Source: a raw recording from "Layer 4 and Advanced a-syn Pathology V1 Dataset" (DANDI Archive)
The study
Alpha-synuclein preformed fibrils, which seed Lewy-like aggregates, were injected into mouse primary visual cortex (V1). Neuronal calcium was then imaged there in vivo, in layer 4 (Scnn1a-Cre:GCaMP8s mice, 3-6 months later) and at an advanced stage (Thy1-jRGECO1a mice, 11-13 months later).

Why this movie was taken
It is one of many recordings collected to follow cortical activity, with spontaneous and visual stimulation runs. This is a spontaneous run in live Thy1-jRGECO1a mouse 1232, 12 months after injection; the file does not say whether it received fibrils or was a control. Two-photon imaging shows jRGECO1a, a red calcium indicator in excitatory neurons that brightens when they fire; it does not label aggregates. Left: fluorescence, fixed contrast. Right: rise above baseline (dF/F against each pixel's 30th percentile in this clip), black 0% to white +35%; fine speckle is noise and embossed edges are tissue motion. The clip covers 59.6 s in 150 frames, 0.4 s apart, each averaging 4 raw frames (10 Hz; raw frames 2145-2744 of 3000). Frames were rigidly aligned (largest shift 5 px) and smoothed in time and space, so brief events are blurred. Bleaching is uncorrected. Scale and imaging depth are not given; the picture may be rotated or mirrored. The excerpt was not chosen for its content and may be uneventful.

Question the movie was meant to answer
What spontaneous calcium activity, if any, occurs in this field, where and when, and can it be told apart from noise and tissue motion?

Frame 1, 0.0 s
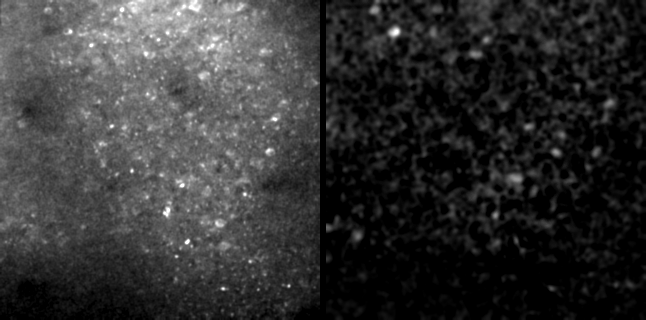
This is the visual cortex of a living mouse, where excitatory neurons sit in a dense felt of axons and dendrites, the neuropil. When a neuron spikes, voltage-gated channels admit calcium, jRGECO1a binds it and brightens, and pumps and buffers then clear it over hundreds of milliseconds to seconds. With no stimulus driving V1, any firing should reflect ongoing recurrent and thalamic input and the animal's arousal. The run asks whether such firing can be seen here 12 months after injection. Aggregates are unlabelled, and this mouse's treatment is unknown.

The indicator fills a hazy neuropil with a few rounded, probable cell bodies and many compact bright puncta. Some puncta may be cross-cut dendrites; others could be lysosomal jRGECO1a, known from other work, or age-related lipofuscin, neither of which would report spikes. Dark patches are probably blood vessels or their shadows.

At this moment the population looks mostly quiet, with no field-wide rise. The strongest elevation coincides with a compact bright structure near one edge, and a weaker one overlies a rounded, probable cell body. Several fainter, blob-like rises stand slightly above the speckle. These are candidates for calcium elevations already under way; only a subsequent decay in place would separate them from noise or drift.

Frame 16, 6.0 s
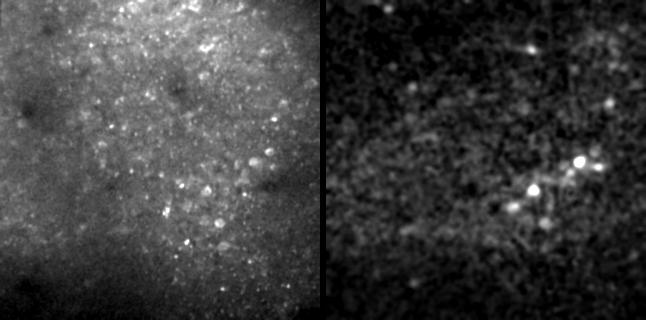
Small groups of excitatory neurons are now probably firing in brief bouts, mostly in one part of the field. Several spots there brighten at 0.8 s and are quiet by 2.0 s. At 4.8 s a partly different set lights up beside them, and by 6.0 s two rounded, probable cell bodies are among the strongest. One 4.8 s spot persists more weakly in place, while another has gone, so members of the group peak at different times. Beside a dark, probable vessel, a separate small structure stays elevated from 2.0 to 4.0 s, then fades.

Shared recurrent input or a change in arousal could recruit such a group; the frames cannot say which. The faint neuropil rise at 6.0 s may be local axons and dendrites, or out-of-focus signal. In-place rise and fall favours calcium over sideways drift, but some puncta dim as the cell bodies brighten, so a small focus shift may contribute. The strong edge spot at 0.0 s vanishes by 0.8 s and remains ambiguous.

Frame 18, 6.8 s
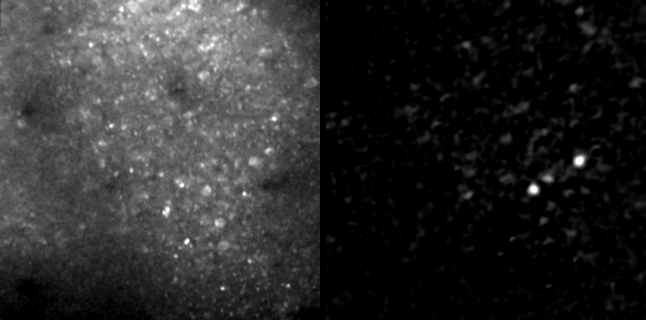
The population bout is ending, and two neurons outlast the rest. The same two rounded, probable cell bodies remain strongly elevated through 6.8 s, while most smaller neighbours active at 6.0 s have faded or are nearly gone by 6.4 s. A weak spot between the two somata appears by 6.4 s and persists. The somata probably fired longer or more intensely, or are clearing a larger calcium load: both reach about +50% dF/F at 6.0 to 6.4 s and are already down to about +35% at 6.8 s, a fall hidden by the saturated display but visible in raw fluorescence. Staying in place while their surroundings darken strengthens the case for somatic calcium signals over noise or sideways drift.

The neuropil haze falls stepwise across almost the whole field, from about +5% to just below baseline, so the 6.0 s rise was broader than a local group. The compact bright puncta keep their brightness meanwhile, which argues against a change in overall illumination and favours waning activity in axons and dendrites. The image is slightly softer at 6.4 to 6.8 s, so a small movement may contribute.

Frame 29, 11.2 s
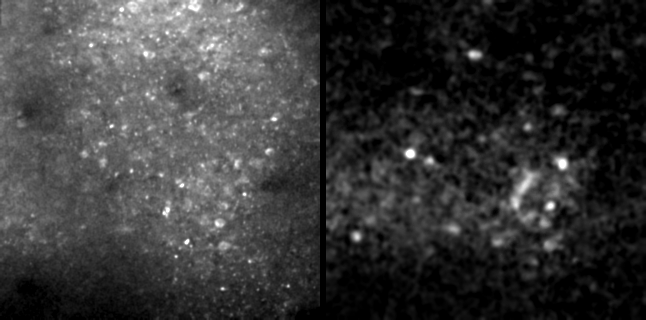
A second population bout is starting after a lull, and it recruits mostly different neurons. Both somata active at 6.8 s are back near baseline by 7.6 s, so their calcium cleared within about 0.8 s, compatible with a brief burst; jRGECO1a in other Thy1 mice halves its signal in under 0.2 s after firing [PMC6181368], so the indicator can follow such a fall. From 7.6 to 9.6 s only isolated spots brighten, including a compact one far from the earlier group that peaks at 9.6 s and is much weaker by 10.4 s.

The neuropil then rises as a faint haze at 10.4 s, and by 11.2 s it is stronger, with several rounded, probable cell bodies lit across the field. This order suggests shared synaptic input drawing axons and dendrites in before or with somatic firing, but smoothing prevents a firm sequence. An elongated rise among the active cells may be a dendrite or out-of-focus process. The haze is confined to a broad band, about 8% above baseline while the upper field stays at baseline, and the puncta stay sharp. Neither a change in overall brightness nor movement explains that, so this is probably real neuropil activity.

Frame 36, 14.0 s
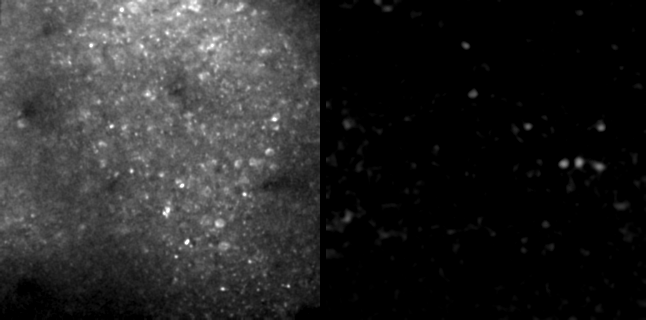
The second bout dies away and, within about a second, a third recruits mostly different neurons, then ends on some members of the first. The haze, the elongated process and most 11.2 s somata fade in place by 12.0 s, and one bright cell of that bout has also dimmed in raw fluorescence, as expected if its calcium is being cleared. One soma stays elevated through 14.0 s, probably from repeated firing.

By 12.8 s a fainter neuropil rise spans nearly the whole field, and two adjacent compact structures brighten, peaking at 13.2 s. One then dims before its partner, so they probably carry separate calcium signals rather than one shared movement. Another cell peaks around 13.6 s, and neighbours beside the persistent soma become visible in raw fluorescence. Shared input with staggered recruitment could produce this.

At 14.0 s a row of three cells near the vessel still stands out: the persistent soma, the upper of the two somata that outlasted the first bout, and a third cell that flared at 5.6 s. Re-use of the same cells suggests that they share input. The haze meanwhile drops about 3% below baseline, which also hides the speckle, because values below baseline are shown as black. The fixed bright puncta keep their brightness, so the neuropil has probably quietened rather than the whole image dimming.

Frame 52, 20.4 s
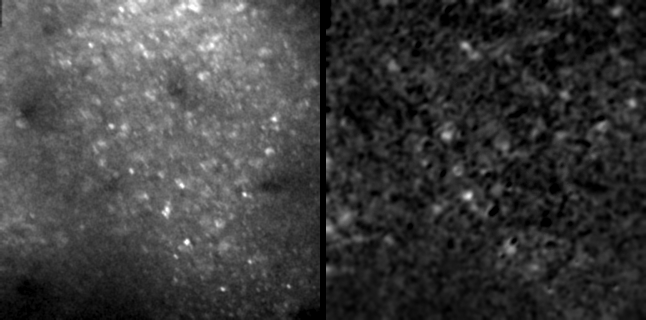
Excitatory neurons return to scattered, brief activity, and brain movement then makes the signal hard to read. The row of three cells from 14.0 s is no longer distinct by 15.2 s. One nearby small structure peaks at 15.6 s and is gone by 17.2 s. A cell far from the vessel rises to about 30% at 16.0 s and fades, one near the upper edge peaks at 16.4 s, and another near the earlier active group lasts from 17.2 to 18.4 s. This staggered rise and fall, each in its own place, favours separate calcium events, probably sparse firing, over one shared displacement.

At 19.2 s the diffuse signal falls about 7% below baseline across the field and the dF/F panel goes black, because values below baseline are not shown. The fixed bright puncta keep their brightness and the tissue is sharp, so this is not overall dimming or refocusing; a lull in shared neuropil activity fits best.

From 20.0 s the tissue moves: by 20.4 s puncta smear obliquely and dark pits flank bright spots in dF/F. The neuropil rebounds to about 6% above baseline at the same moment, as it might if the animal stirred and its arousal rose. A compact structure bright at 15.2 s is bright again in the same place, possibly refiring, but motion leaves that and the other rises here unproven.

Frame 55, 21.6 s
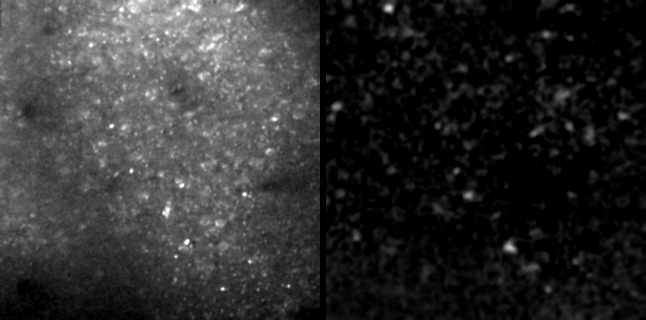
The tissue is settling after the movement, and at most one or two neurons still give a believable calcium signal. Between 20.8 and 21.2 s the smeared puncta become crisp and many finer ones appear, while dF/F haze and speckle drop almost everywhere. Such an abrupt, shared change is partly the brain returning toward its usual position or focus. The neuropil rise that came with the movement also subsides, from about 5% above baseline to almost nothing; bright puncta hold their brightness, so the whole image has not dimmed.

The best candidate overlies a faint, rounded, probable cell body: it stays in place through the smearing, remains strong to 21.2 s and weakens at 21.6 s. It is the structure that was also active at 15.2 s, before the movement, which makes a brief burst followed by calcium clearance more likely than displacement. Its small neighbour condenses from a ring to a point on a bright punctum, so refocusing probably made that rise. A stronger spot outlasts the darkening but abuts another bright punctum, leaving displacement possible. A rise beside the upper edge, distinct only at 21.6 s, needs to decay in place before it can count as firing.

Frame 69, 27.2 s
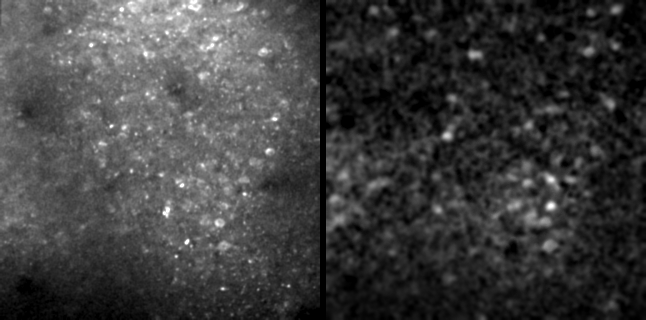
A fourth population bout is starting, after several seconds of sparse firing by individual neurons. The rise near the upper edge lasts through 23.6 s and is gone in place by 24.4 s, so it now counts as a probable calcium event. Another small structure builds from 22.4 s, peaks at 23.6 s and fades by 25.2 s. A rounded, probable cell body then stays strong at 24.4 and 25.2 s, even as nearly everything else darkens, and falls away by 26.4 s. Neither a drop in the neuropil nor a shared shift easily explains one cell standing out alone, making this among the clearest somatic signals so far.

At 26.4 s a faint neuropil haze appears in one patch while the rest stays dark. By 27.2 s the patch is about 10% above baseline against 4% in the upper field, and several spots and at least one probable soma, also brighter in raw fluorescence, light up there. This local start favours shared input to a neighbourhood, probably synaptic. The weaker haze elsewhere, including a second patch in the lower field, is probably the same drive spreading, because the tissue stays sharp and such uneven gains are not a change in overall brightness.

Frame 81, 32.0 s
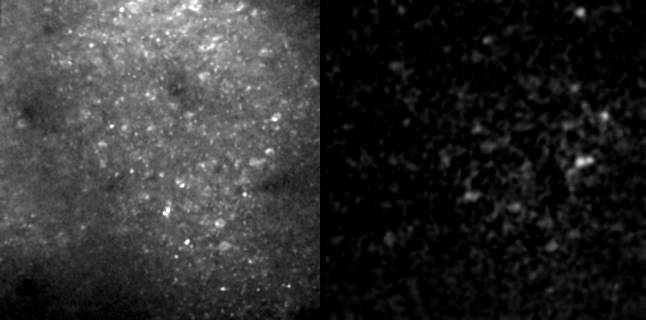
The fourth bout spreads into brief, scattered firing, then a probable fifth recruits a different set of neurons, several of them known from earlier bouts. At 28.0 s compact structures light up well beyond the original patch, but most fade by 28.8 s. One stays fixed until 30.4 s and is gone by 31.2 s, outlasting changes in the surrounding haze. Repeated spikes could sustain its calcium, although dark pits beside it leave some displacement possible. A rounded cell body peaks around 28.0 s and fades gradually, as expected for calcium clearance.

The neuropil patch from 27.2 s weakens by 29.6 s and returns in the same neighbourhood at 30.4 s, before an adjacent pair and an elongated structure brighten at 31.2 s. Recurring local synaptic input would fit. The pair is the same one that lit together at 13.2 s. The elongated signal lies over an oval, probable cell body, brighter in raw fluorescence, which is the upper soma of the first bout with a close neighbour. It survives at 32.0 s as haze and speckle sink back to baseline, favouring somatic calcium; a spot abutting a bright punctum is less secure.

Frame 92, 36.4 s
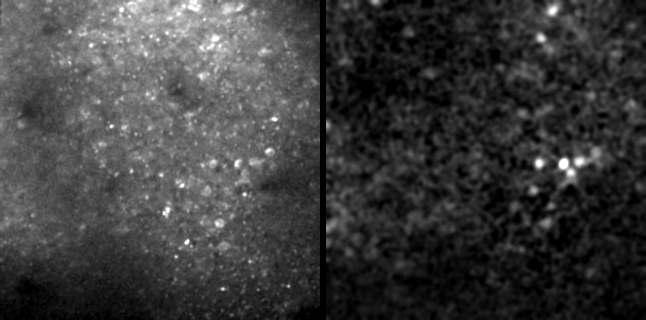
A strong local bout recruits neighbouring excitatory neurons in turn for about three seconds, the clearest clustered activity so far, and many of them are the cells of the first bout at 4.8 to 6.8 s. At 32.8 s the neuropil sinks below baseline over most of the field, yet a few cells of this neighbourhood stay faintly visible. By 33.6 s several compact structures flare within a local neuropil haze, about 14% above baseline, while the upper field stays near baseline. That contrast favours shared local input, although out-of-focus cells could add to the haze. Both somata that outlasted the first bout are among the cells lit at 33.6 s.

Two other structures dominate at 34.4 and 34.8 s, both of which were also bright at 4.8 s. By 35.6 s signal is growing nearer the dark, probable vessel, and at 36.4 s a row of cells there stands out, several as rounded, probable somata also brighter in raw fluorescence. The strongest, which is the persistent soma of 11.2 to 14.0 s, builds in place from 34.4 s, probably by repeated firing. The oval cell from 32.0 s fades, flares at 33.6 s and rises again at 36.4 s, suggesting separate bursts. In the first bout the lower structures led and the two somata followed; here the order is reversed. Shared input or recurrent excitation within a recurring group fits better than a fixed travelling wave.

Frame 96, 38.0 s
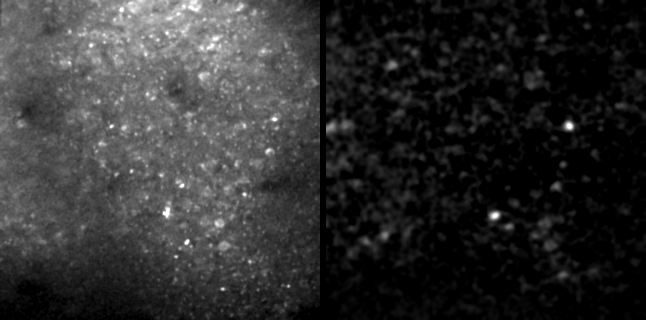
The clustered bout ends as the row of neurons beside the dark, probable vessel clears its calcium. The row holds through 36.8 s. Its outer somata and the hazy process below them weaken by 37.2 s, and the strongest cell falls at 37.6 s and is almost gone by 38.0 s. These somata also sink back into the neuropil in raw fluorescence. The last cell probably carried the largest load, although its saturated display may hide an earlier decline. Graded, in-place decay that starts while the surrounding speckle persists is strong evidence for somatic calcium, because the field-wide darkening comes mainly at 38.0 s and only exaggerates the ending.

Sparse activity follows elsewhere. Several weak spots on the opposite side peak around 37.2 s and mostly fade. A compact structure near the row builds from 37.2 s and stays strong through the darkening, so it probably carries calcium. Another rise, from 37.6 s, abuts a bright punctum that changes shape, so displacement could explain it.

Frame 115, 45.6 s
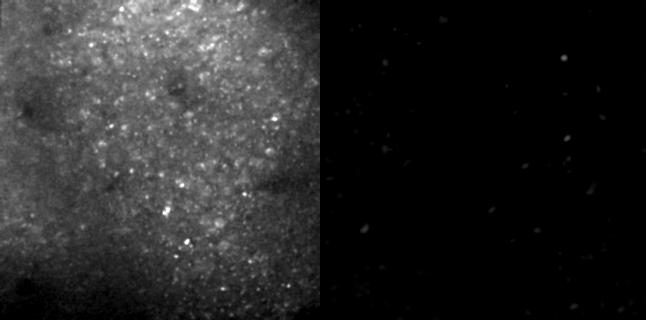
Excitatory neurons now fire sparsely, a few at a time, rather than in a dense bout like the one that recruited the row beside the vessel. Both strong 38.0 s spots are gone by 39.2 s while the surrounding haze and speckle rise, so calcium clearance fits, although the one abutting a bright punctum may still be displacement. A cell in the lower field meanwhile peaks at 39.2 s and fades by 40.0 s.

By 40.4 s a few compact structures stand out together on the vessel side, and they largely repeat the set of 13.2 to 14.0 s: the strongest soma of the row, one of the adjacent pair, and a cell just below a fixed bright punctum that makes the punctum look doubled. That cell flared at 13.6 s too, and the tissue is sharp now, so a second recruitment of the same cells is more likely than movement. The member of the pair stays visible through 41.6 s.

Two widely separated structures appear weakly at 43.2 s, strengthen in place by 44.4 s and are lost by 44.8 to 45.6 s. Their build-up suggests separate cells firing, perhaps with common input, although the image is a little smeared from 42.0 to 44.4 s. By 45.6 s the neuropil has fallen about 5% below baseline, which blanks the dF/F display; bright puncta are unchanged, so shared activity has probably ebbed, but this darkness does not show that every neuron is silent.

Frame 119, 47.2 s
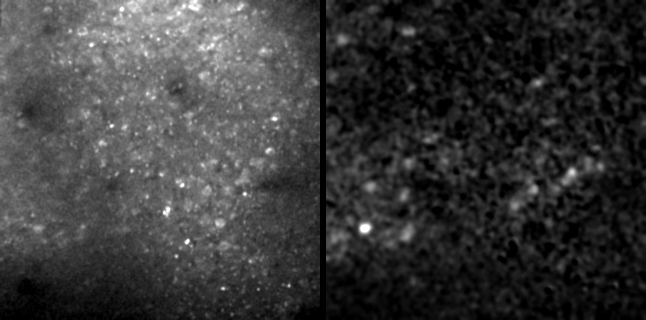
A neuron far from the vessel is firing strongly, and a probable new bout is beginning around it and beside the vessel. Its rounded, probable cell body is barely elevated at 45.6 s, climbs in place to about +40% at 46.4 s and stays at about +55% to 47.2 s, with a matching rise in raw fluorescence. Repeated spikes adding calcium faster than it is cleared would explain this build-up. The same cell flared more briefly at 16.0 s. A separate compact structure peaks between 46.0 and 46.4 s and is gone by 47.2 s while the surrounding speckle grows, so calcium clearance fits.

Several weaker neighbours of the strong cell emerge at 46.8 s within a local neuropil haze and persist. By 47.2 s an oblique chain of spots also appears beside the vessel. It retraces the chain of 5.6 to 6.0 s, including the lower of the two somata that outlasted that bout, so the same local group is probably re-engaged, more weakly. The neuropil returns field-wide, to about 4% above baseline, as fine puncta soften a little; a small movement may add to the weaker rises, but the dominant cell began before most of that recovery.

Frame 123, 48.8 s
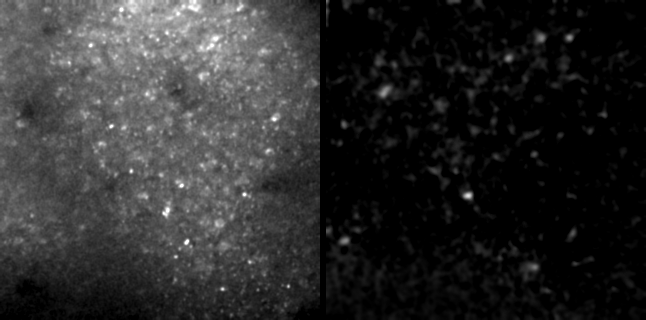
The bout that began at 47.2 s ends within about a second, and a few other neurons then become active. The dominant cell far from the vessel weakens in place at 47.6 s, is faint by 48.0 s and gone by 48.4 s. Its decline starts while most speckle remains, so calcium clearance fits. The oblique chain beside the vessel keeps its arrangement through 47.6 s as the haze around it thins, making real activity in that group more likely than at 47.2 s. Its members then fall in steps between 47.6 and 48.4 s, some sooner than others, without a matching change in sharpness, as expected for calcium being cleared cell by cell.

A small structure near the dominant cell, distinct from it, peaks around 48.4 s. Two others strengthen from 48.0 s and persist against the darkness. One overlies a faint, probable cell body now clearer in raw fluorescence, and it is the cell that was active at 15.2 s and during the movement at 20.4 to 21.6 s. Its reappearance with no smearing makes somatic calcium likely in all three; the weaker upper spots are less secure.

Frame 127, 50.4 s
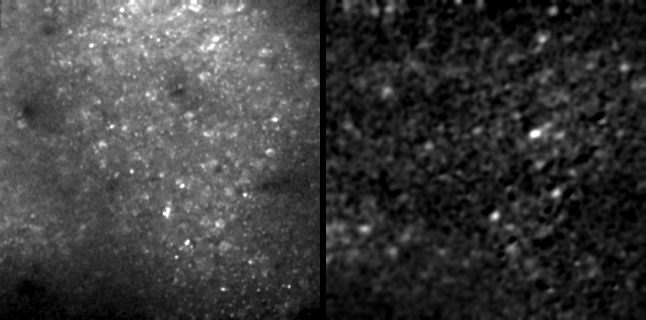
Two neurons finish their calcium events, and another probably begins firing as the tissue moves again. The faint, probable cell body from 48.8 s stays strong at 49.2 s, weakens at 49.6 s and is gone by 50.4 s, when it is also less distinct in raw fluorescence. One of the weaker upper cells fades more slowly, mostly by 50.4 s. Both decline while the surrounding haze and speckle rise, so calcium clearance fits better than a brightness dip. A small structure beside a dark, probable vessel rises briefly at 49.6 to 50.0 s.

The strongest new signal appears weakly at 50.0 s and saturates at 50.4 s, with a matching brighter spot in raw fluorescence. Its short, oblique extension could be a dendrite, or smear from movement. Dark pits and a ring form from 49.6 s, so displacement is likely too. Two other rises, one at 49.6 to 50.0 s and one at 50.4 s, abut bright puncta and are poor evidence of firing. The returning haze spans almost the whole field and does not by itself show a new population bout.

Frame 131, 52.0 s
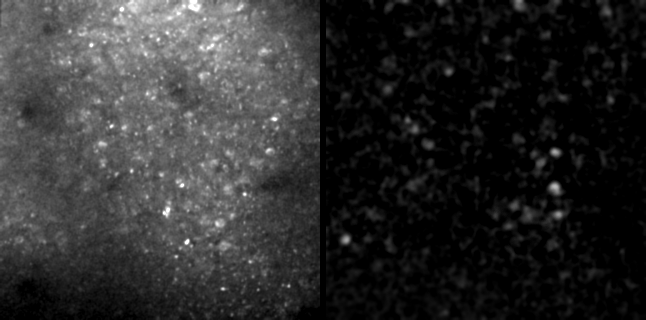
Neurons near the dark, probable vessel keep a believable calcium signal as the tissue settles, while most other rises disappear. A lower signal is present from 50.4 s and persists through 52.0 s, becoming rounder as the haze and speckle collapse and lying over a faint, probable cell body. Its centre moves about half a cell width between 50.8 and 52.0 s while fixed puncta stay put, so one cell is probably fading as a close neighbour takes over; refocusing could also contribute. The upper one emerges weakly at 51.2 s and strengthens by 51.6 s against the darkness, so a new burst is likely. It is the cell that stayed active from 28.0 to 30.4 s.

The strong structure with an oblique extension holds until 50.8 s, breaks into a faint patch at 51.2 s and is then lost. That abrupt change of shape, before most speckle vanishes, makes displacement more likely than I suggested at 50.4 s. Two other strong rises, near the upper edge and in the lower field, sit on or beside bright puncta and fade during refocusing, so neither proves firing. A spot far from the vessel, distinct only at 52.0 s, lies where a small structure peaked at 48.4 s, but it needs to persist.

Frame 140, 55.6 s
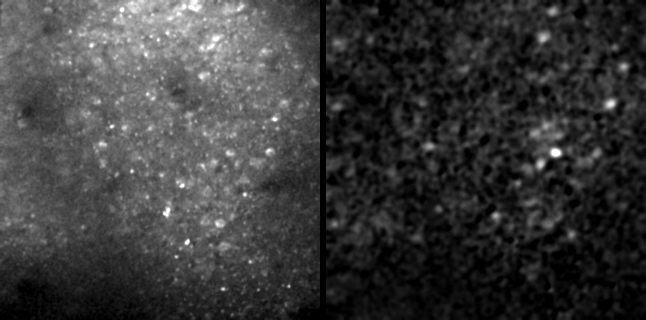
Excitatory neurons near the vessel on the right recruit one another in turn again, after brief sparse firing. Both vessel-side cells from 52.0 s are gone by 52.8 s; so is the unconfirmed distant spot, which stays ambiguous. A strong signal nearby at 52.8 s fades in place through 53.6 s; it is the upper soma of the first bout, active again.

At 54.4 s at least four compact structures flare together, some matching rounded, probable somata brighter in raw fluorescence, though one abuts a bright punctum. Three weaken by 55.2 s and are faint or gone by 55.6 s; the fourth is already lost by 55.2 s. Surrounding speckle persists, so calcium clearance fits.

Meanwhile the upper vessel-side cell from 52.0 s reappears in place by 55.2 s and strengthens, joined at 55.6 s by the weak neighbour that accompanied it earlier, which is the outermost soma of the row of 36.4 s. Another probable cell, active at 52.8 s and quiet by 53.6 s, also returns; it was active around 28.0 s too. Such repeats favour genuine firing, probably bursts. A small neuropil patch persists beside the pair from 54.4 s, consistent with shared local synaptic input, though out-of-focus cells could contribute.

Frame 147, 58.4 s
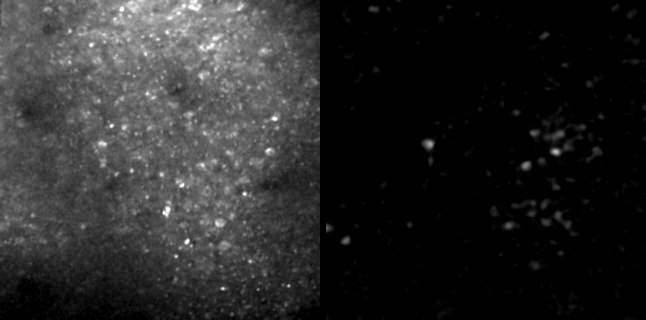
The vessel-side group fires again about two seconds after its last bout, with partly the same members, and a probable distant neuron joins in. The pair from 55.6 s peaks together at 56.0 s, when the weaker partner catches up. Both weaken by 56.4 s; the stronger is lost by 56.8 s and its partner is faint. A cell just below, the rounded one of 52.0 s, is active again at 56.4 to 56.8 s and then clears while speckle persists, as expected for calcium. At 57.2 s a single cell farther along, last seen at 23.6 s, flashes briefly.

At 57.6 s the stronger member of the pair reappears faintly in place and, by 58.0 s, flares beside the cell that was among the strongest at 54.4 s, as the adjacent neuropil patch returns. This repeated pairing of cells and patch strengthens the case for shared local synaptic input, although out-of-focus cells could still contribute.

Far from the vessel, a signal rises over the same time with a short process below, possibly a dendrite or a second cell. It sits on a compact structure that is bright throughout, so it is less secure as a soma. At 58.4 s the neuropil drops below baseline and the speckle disappears, yet this signal and the local group remain visible, favouring genuine activity.

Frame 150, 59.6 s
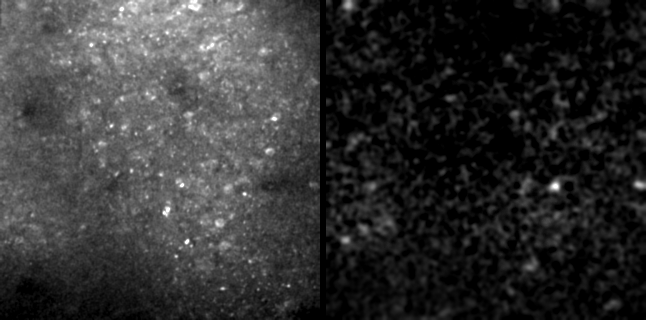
The vessel-side group and the distant neuron finish firing, and one cell near the vessel starts again. The distant, probable neuron and the local pair fade almost completely by 58.8 s, when the neuropil is lowest, about 5% below baseline. Neither recovers as haze and speckle return at 59.2 to 59.6 s, so calcium clearance explains their loss. Bright puncta do not dim with the neuropil, so the dark moment is probably a lull in shared activity rather than a loss of image brightness.

The restarting cell lights up at 59.2 s and strengthens to about +30% by 59.6 s over a faint, rounded, probable cell body now clearer in raw fluorescence. It is the cell seen at 52.0 s and again at 56.4 s, so a third burst is likely, although a dark pit near an adjacent bright punctum leaves some displacement possible. A rise at the field edge is less secure. In the lower field, another structure strengthens through the darkness and weakens by 59.6 s despite the recovering speckle, a good calcium candidate.

The clip ends with sparse firing between brief local bouts still the best reading; the final haze only returns the neuropil to slightly above baseline and is not a new population event.

